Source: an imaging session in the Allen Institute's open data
# When a mouse quits its task, deep visual cortex follows its legs

Sixteen minutes into an hour of looking for changes in a stream of pictures, this mouse stopped working for water. The pictures kept coming, and the mouse went on running in bouts, with rests in between. That accident separates two things that often travel together: doing a visual task and moving.

Excitatory neurons deep in its primary visual cortex followed the movement. When the idle mouse ran, they answered the pictures at least as strongly as they had while it worked. When it stood still, their responses fell by 60%, and as its pupil narrowed the surrounding tissue began to ring at nearly four cycles per second. Throughout, the cells kept marking changes of picture, and the running mouse often slowed at changes it no longer reported.

## The circuit and the experiment

Primary visual cortex receives the eye's signals through the thalamus. The plane imaged here lay 375 µm down, nominally in the upper part of layer 5, whose pyramidal neurons carry cortical output to other areas and to targets such as the striatum and superior colliculus. Depth is the only evidence for the layer, and these particular cells' targets are unknown.

The mouse, a four-month-old male, made the calcium indicator GCaMP6f in its excitatory neurons, which therefore brightened when they fired. A two-photon microscope followed 139 distinct cells in a patch about 0.35 by 0.4 mm, 31 times a second. It also recorded the neuropil, the mesh of axons and dendrites between the cells, which reports the pooled activity of many neurons. Cell responses below are percentage rises in fluorescence with the neuropil's glow removed. "Inferred firing" is estimated from the sharp onsets of those rises.

One of eight natural pictures flashed for a quarter of a second every three quarters of a second. After a number of repeats the picture changed, and a lick within three quarters of a second earned water. There were 344 changes, the first five rewarded automatically, and 182 flashes were omitted. The mouse had met these pictures in seven earlier sessions, so they were no longer new. Five minutes of grey screen came before and after the task, and a 30-second film, shown ten times, ended the session.

In the first 16 minutes the mouse ran about 90% of the time. It licked within 1.2 seconds of 39 of 79 changes, against 9% of repeated flashes, but so slowly that only 18 licks earned water. Afterwards it answered 1 of 260 changes and ran a quarter of the time, at nearly its earlier speed. This gives three states to compare: running while working, running after quitting, and standing still after quitting.

## Running sets the size of the response

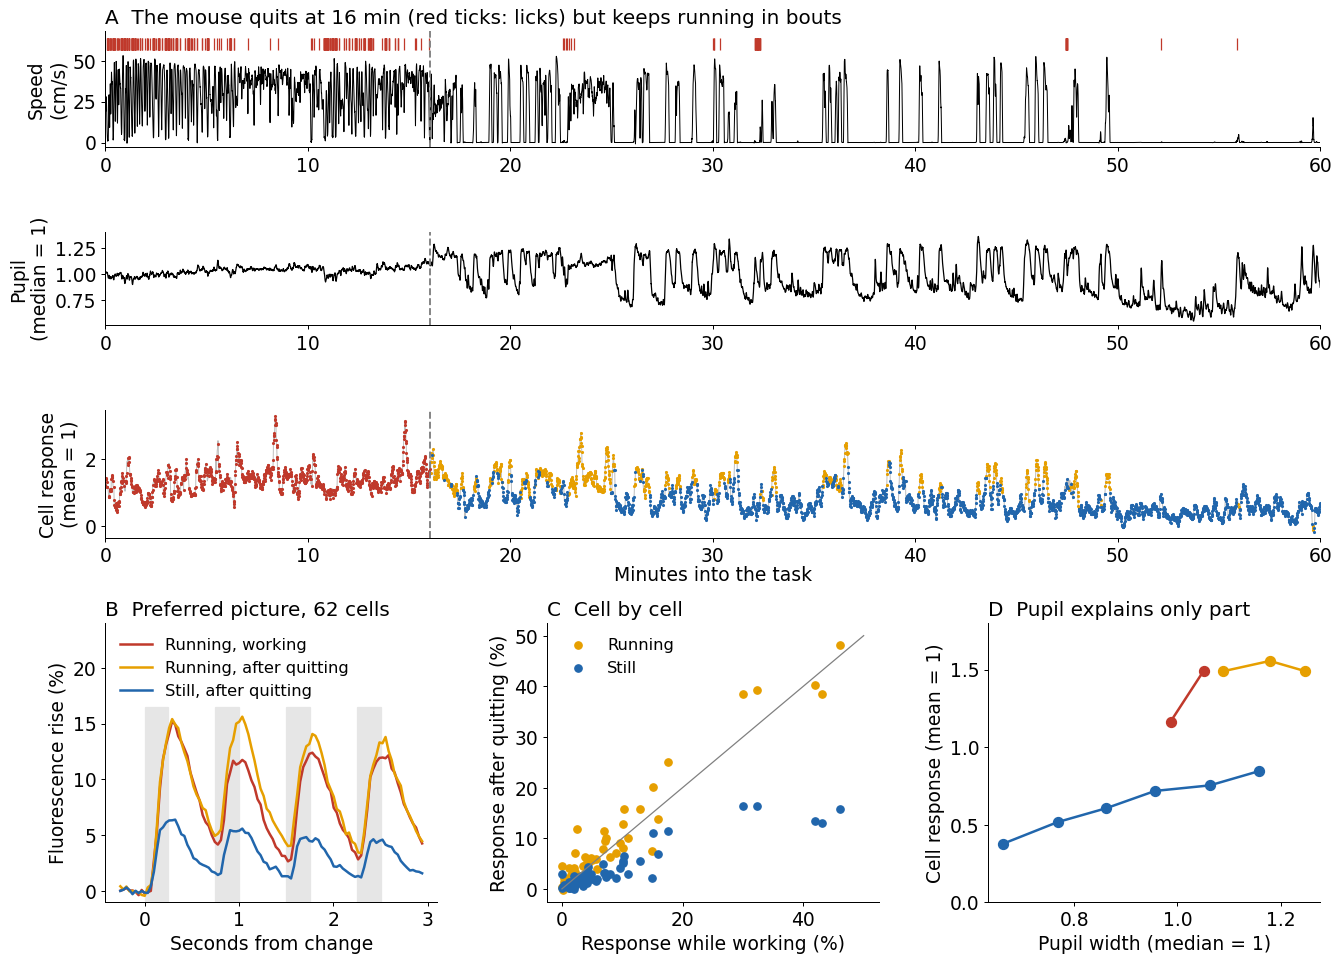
Sixty-two of the 139 cells (45%) responded reliably, by at least 2%, when one of the pictures appeared. These picture cells began to brighten within a tenth of a second. Their response to their preferred picture averaged 7.5% while the mouse worked, 8.5% while it ran after quitting, and 3.4% while it stood still.

Running thus multiplied the response by 2.5 (95% interval 2.3 to 2.7), and 58 of the 62 cells were stronger for it. Quitting cost them nothing. Their response to a change was 1.02 times its working value (0.91 to 1.14). The pupil was about 15% wider in idle running than in work, but responses were alike at similar pupil sizes too. The neuropil's response was about 8% lower after quitting, a decline that had mostly happened while the mouse was still working.

The boost behaved much like a switch. It was complete in the first second of a bout. It was the same at 5 to 15 cm/s as above 35 cm/s, though the low speeds came mostly as the mouse sped up or braked. It was largely gone two to four seconds after a stop, when the pupil was still wide. Arousal, judged by the pupil, added a separate, graded effect: in the still mouse, responses roughly doubled from the narrowest pupils to wide ones. But at equally wide pupils, running raised the response by a further 60 to 90%.

The difference held when gaze or brain displacement was similar in the two states, and within a single late stretch of the session. Resting fluorescence differed by only about 1%, which argues against cells slipping out of focus. Running did not excite everything, however. Counting all activity during the flashing pictures, it raised 70 cells and lowered 16.

Acetylcholine is a good candidate for the switch. In other mice, cholinergic axons in visual cortex signal whether the animal is running rather than how fast, and stimulating them enlarges layer 5 responses (Yogesh and Keller, 2024). That matches the indifference to speed seen here, although no transmitter was measured and a change in thalamic input could also contribute.

## A handful of cells can name the picture

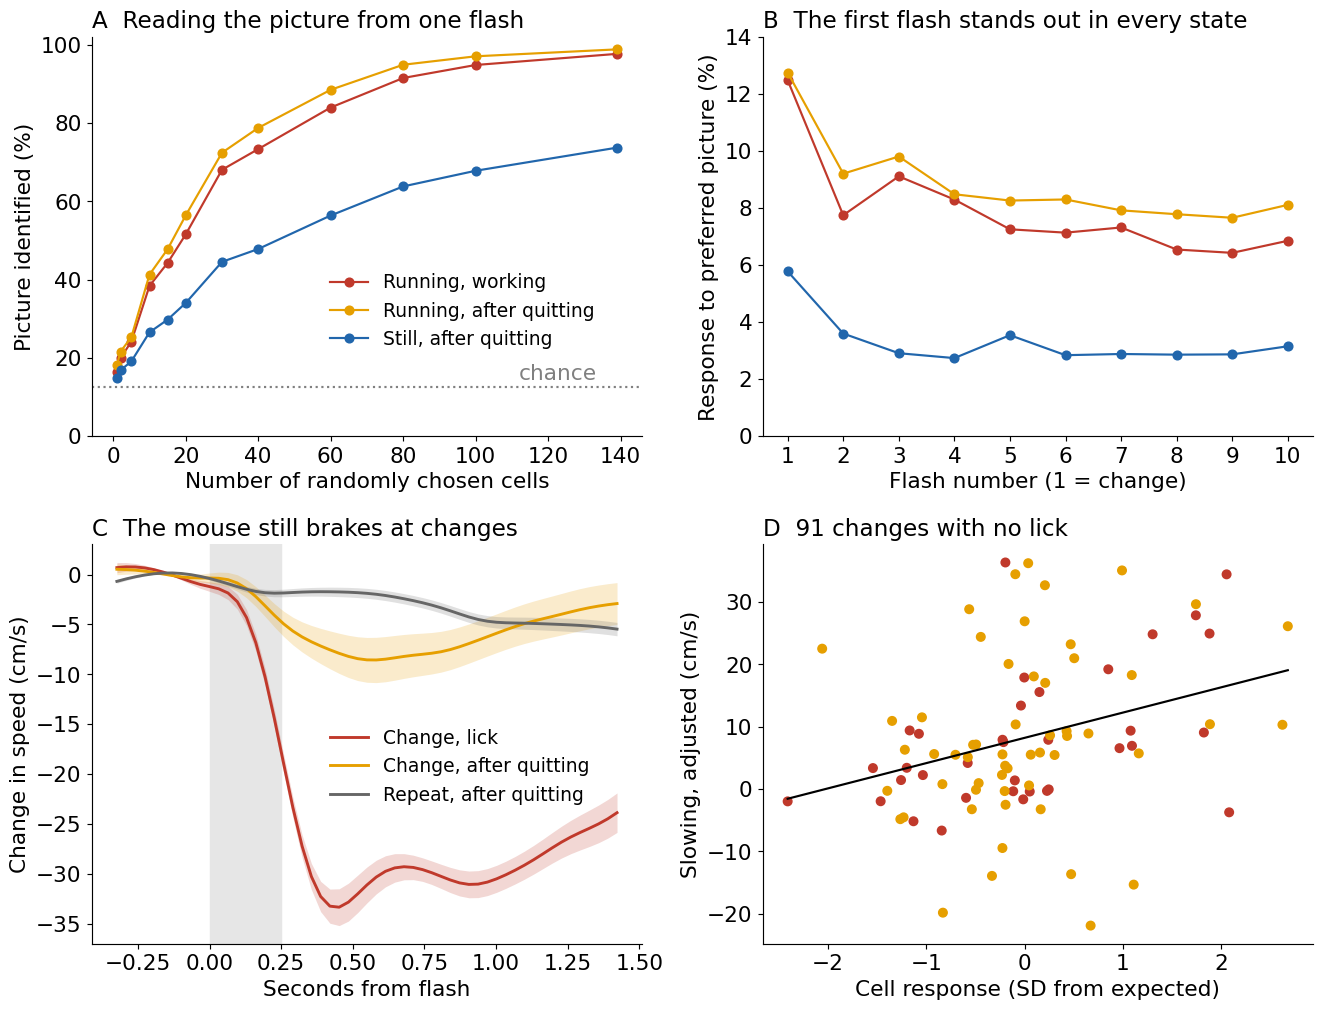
Strong responses were sparse. Each picture recruited 8 to 15 cells, and 40 of the 62 picture cells reached the 2% mark for only one of the eight. A simple weighted sum of all 139 cells, tested on flashes it had not learned from, named the picture from the rise at one flash 98% of the time in the working mouse. It scored 99% in the idle running mouse and 74% in the still mouse, where chance is 12.5% (panel A). Stillness also scored lowest on other measures, from 51% in inferred firing to 89% when calcium left by earlier flashes was counted.

The information was unevenly shared. In the idle running mouse, the eight most informative cells alone gave 96%, a level that took 80 to 100 randomly chosen cells. The rest were not useless: without the best twenty, accuracy was still 83%. Stillness made each cell worth much less, so that all 139 did about as well as 30 did during running. The same cells also revealed whether the mouse was running, with 78% accuracy from 20 cells and 92% from all.

What changed between states was mainly the strength of the code. Cells that responded strongly during running were also the strong ones at rest (correlation 0.96), and a readout learned only in stillness was 98% correct during idle running. A downstream neuron could therefore keep one set of synaptic weights for both states. The likely arrangement is that fixed visual connections decide which picture a cell prefers, while the state signal decides how far its response rises above the noise.

## The cells mark a change whether or not it is reported

The first flash of a new picture drew a larger response than its later repeats: 1.9 times larger in the working mouse, 1.65 times in the idle running mouse and 1.9 times in the still mouse (panel B). The exact figure is soft, because calcium lingers from one flash to the next. Across states it is 1.4 if the lingering signal is allowed for, and 2.8 in inferred firing. On the cautious measure, 24 of the 62 cells weakened with repetition and three grew stronger.

In inferred firing, the first flash was also easier to read. The still mouse's cells identified a newly changed picture 77% of the time and a repeated one 49% of the time; in idle running the figures were 98% and 83%. In fluorescence the gap was small once lingering calcium was allowed for. Repetition cut the response by a similar fraction in every state, and probably cost more at rest because the response was already close to the noise.

Recovery seemed to have two speeds. One omitted flash was enough to enlarge the next response by 15 to 65%, depending on the measure. The neuropil also held a much longer trace. Its response to a change was 17% below average if that same picture had been shown within the last 20 seconds, and 12% above average if it had been absent for more than 100 seconds. The cell bodies showed this weakly at most.

Modelling of this task suggests that synapses which weaken with use can supply the memory needed to detect a change (Hu and colleagues, 2021). Such a mechanism needs no motivation, which fits the change response's survival after the mouse quit. The slow trace may lie mostly in the fibres arriving here, but that is a guess; the neuropil is also simply a less noisy signal.

## The legs still answer

By the measure of licking, the mouse ignored the last 44 minutes. Its running says otherwise (panel C). When a change caught it running after it had quit, it slowed by 8.1 cm/s on average, against 1.9 cm/s after a repeated flash (56 changes, p = 0.002). It lost more than a quarter of its speed on 41% of those changes and 18% of repeats. The slowing began about a quarter of a second after the picture appeared. It looked like a small version of the near-complete stop that the working mouse made before licking.

The cells partly tracked this hesitation. Panel D shows 91 changes met at a run and with no lick, those before quitting in red and those after in orange. A larger response in the cells tuned to that picture went with harder braking (rank correlation 0.36, allowing for picture, speed, pupil and time). The link was absent for repeated flashes (0.02), so slowing does not by itself enlarge responses. But in the first 0.2 seconds, before braking was under way, it was weak and depended on the measure (0.03 to 0.26), which leaves open whether the cells led the legs.

Against a simple chain from these cells to action, their response did not predict whether the working mouse licked (79 changes, p = 0.38). One reading is that the change signal still reaches circuits that interrupt locomotion, while the decision to lick is gated elsewhere by motivation. The evidence is a modest correlation, and a passing fluctuation in alertness could produce it too. What is clearer is that a missed change was not necessarily an unseen one.

## At rest, the flashes make the tissue ring

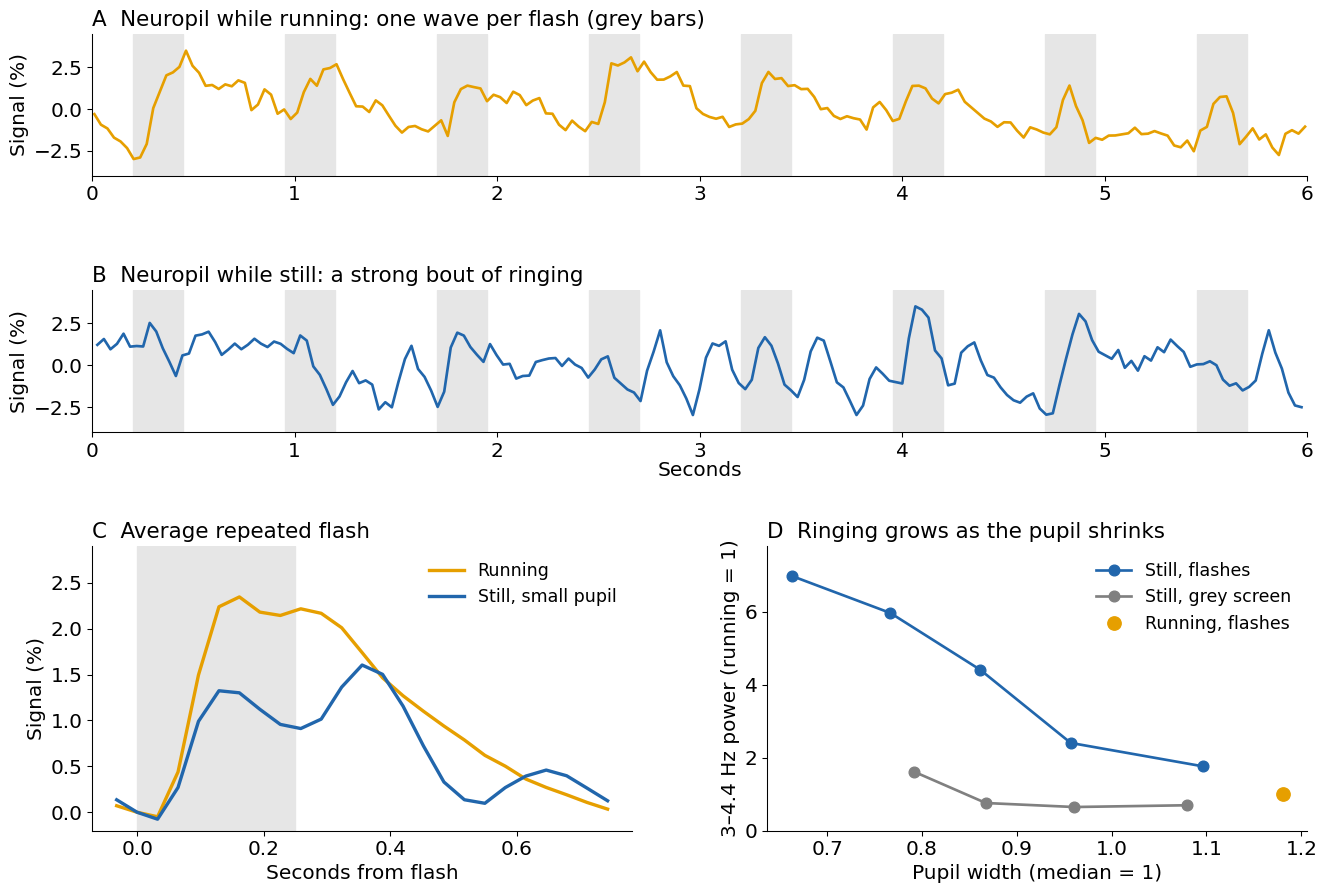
Stillness altered the shape of the response as well as its size. In the running mouse, each flash raised one wave in the neuropil, which then decayed smoothly. In the still mouse with a narrow pupil, the average flash raised three, peaking at about 0.13, 0.36 and 0.65 seconds. The second could be a response to the picture's disappearance. The third came 0.4 seconds after the screen had gone grey.

The waves were more than a fixed echo of each flash. Beyond the average response, the neuropil's fluctuations at 3 to 4.4 Hz carried about six times more power in this state than during running. They formed a modest peak near 3.6 Hz on top of a broader rise in slow activity. Their power grew steadily as the pupil shrank (rank correlation −0.54), in the early, middle and late parts of the idle period alike.

Brain movement is an unlikely cause, because sideways movement at these frequencies was smallest when the ringing was greatest. Stillness alone did much less. On the grey screen, at similar pupil sizes, the power was roughly three to six times lower, although the pupil was seldom narrow there. The rhythm seems to be favoured by a quiet brain together with a visual push.

Electrical recordings in other mice have found visually evoked 3 to 5 Hz oscillations that reduce the responsiveness of cortical neurons, though those occurred at high and low arousal alike (Einstein and colleagues, 2017). Other work has tied such rhythms to the loop between thalamus and cortex (Nestvogel and McCormick, 2022). The ringing here may be the same phenomenon, perhaps encouraged by flashes that last about one cycle. Two cautions apply. The evidence comes mainly from neuropil, so it does not show which cells take part. Also, some mice carrying this indicator transgene have epileptiform events (Steinmetz and colleagues, 2017), which cannot be excluded without an electrical recording.

## Six cells live in the gaps

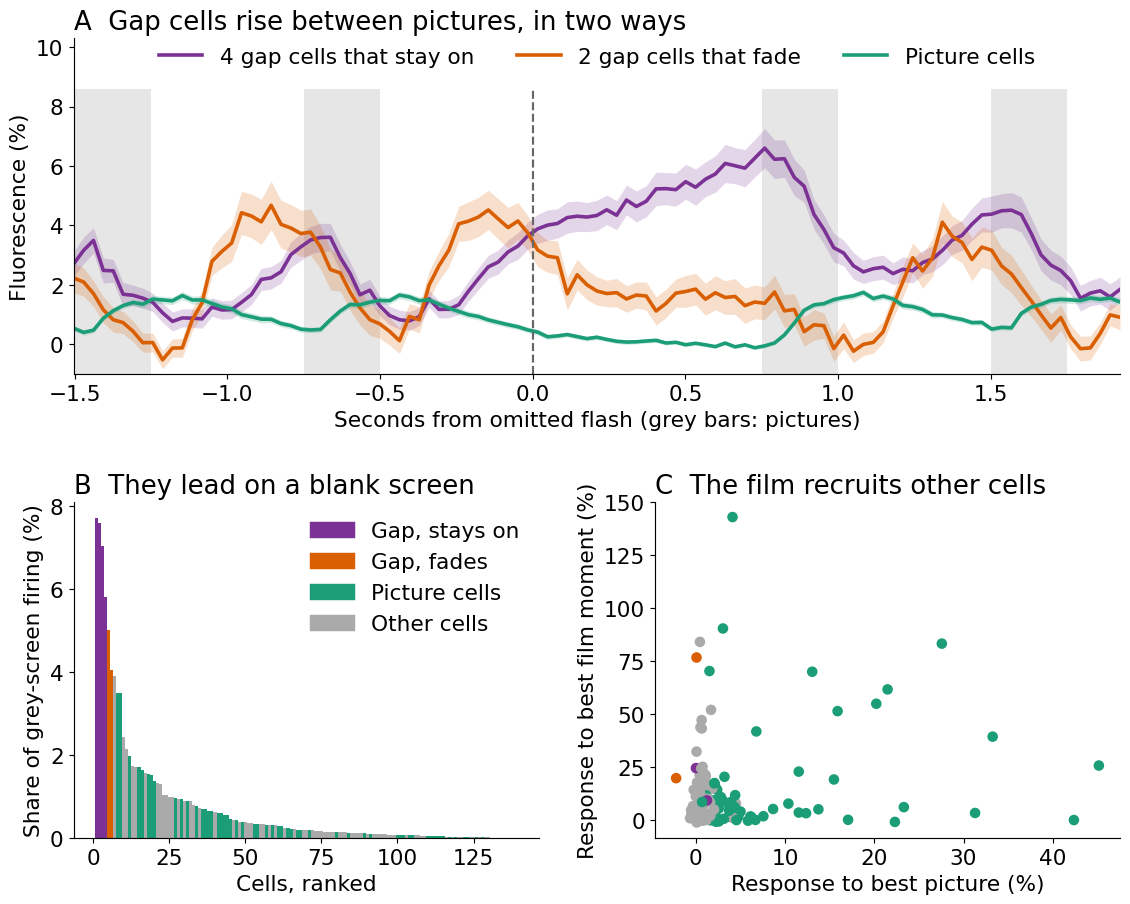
Six cells ran opposite to the picture cells. They brightened during the grey interval after most or all of the eight pictures, and were dim while a picture was showing. Nearly the same cells led on this measure in separate halves of the trials.

A rise before each flash looks like anticipation, but these cells suggest a plainer account. They topped the ranking of activity during the long grey periods, when there was nothing to anticipate (panel B). Though only 4% of the population, they supplied 35% of its inferred firing there, and pictures cut their firing to less than a tenth of that level. They are probably spontaneously active neurons that pictures silence through local inhibition.

Omitted flashes revealed two kinds (panel A). Four gap cells stayed up or kept climbing until the next picture came, as expected of cells released from suppression. The other two peaked 0.3 to 0.4 seconds after a picture ended and then faded even when none followed. They seem to answer the picture's disappearance, perhaps by rebounding from inhibition.

Omissions produced no general surprise signal. The picture cells simply went on fading. Only three or four of the 139 cells brightened significantly during an omission, two of them gap cells. Ramping between familiar pictures is known in VIP inhibitory neurons of the upper layers and is rare in excitatory cells there (Garrett and colleagues, 2020). It was rare in this deeper patch too, and release from suppression may be enough to explain it.

The picture cells, by contrast, were mostly quiet without their picture, and so was the coupling between them. Two cells that preferred the same picture fluctuated together slightly from flash to flash (correlation 0.030, against 0.005 for other pairs). That bond came from flashes of their shared favourite (0.08), and was undetectable during other pictures or on the grey screen. It probably reflects a common drive that varies in strength. A typical picture cell had only about ten detectable bursts in ten minutes of grey, too few to tell whether such cells also reactivate together.

## The quiet cells are not blind, and preferences are not clustered

The 77 cells that did not count as picture cells might seem to be unresponsive. Many did answer a picture faintly, and the film drove many of them harder. Counting reliable responses of any size, the pictures reached about 100 of the 139 cells and the film 123. Counting only rises of at least 2%, the pictures reached 62 and the film 87, including about 45 of those 77. A cell's best picture response said almost nothing about its best film response (rank correlation about 0.1; panel C). Probably many of these neurons are narrowly selective, and eight still pictures suit fewer of them than the many moving scenes of a film.

With the mouse still in both cases, inferred firing was 2.4 times higher during the film than during the stream of flashes. Blank intervals and repetition could account for that, since the first flash of a new picture, while it lasted, drove at least as much firing as the film.

Position in the patch said almost nothing about preference. Picture cells 30 to 60 µm apart shared a favourite 13% of the time, and cells more than 200 µm apart did so 12% of the time, as expected by chance. Shared fluctuations were similarly flat (0.008 and 0.005). Only the closest neighbours were more alike, and light leaking between them could account for that. This fits the intermingled layout known for mouse visual cortex, in which a cell's connections matter more than its exact place.

## What this one session shows

In this patch of one mouse, picture identity decided which cells fired, recent history favoured what had just changed, and running and arousal set the strength of the result. Working for water added nothing detectable to the cells' responses. That conclusion has limits: the mouse was a slow performer even at its best, it worked only at the start, and it almost never worked while standing still. A keener animal might show an effect of attention that this one lacked.

Even so, comparing its working period with its idle period while ignoring the legs would have suggested that visual cortex fades when motivation does. Here the cells responded in full when the mouse ran, so the failure to lick probably arose further downstream.

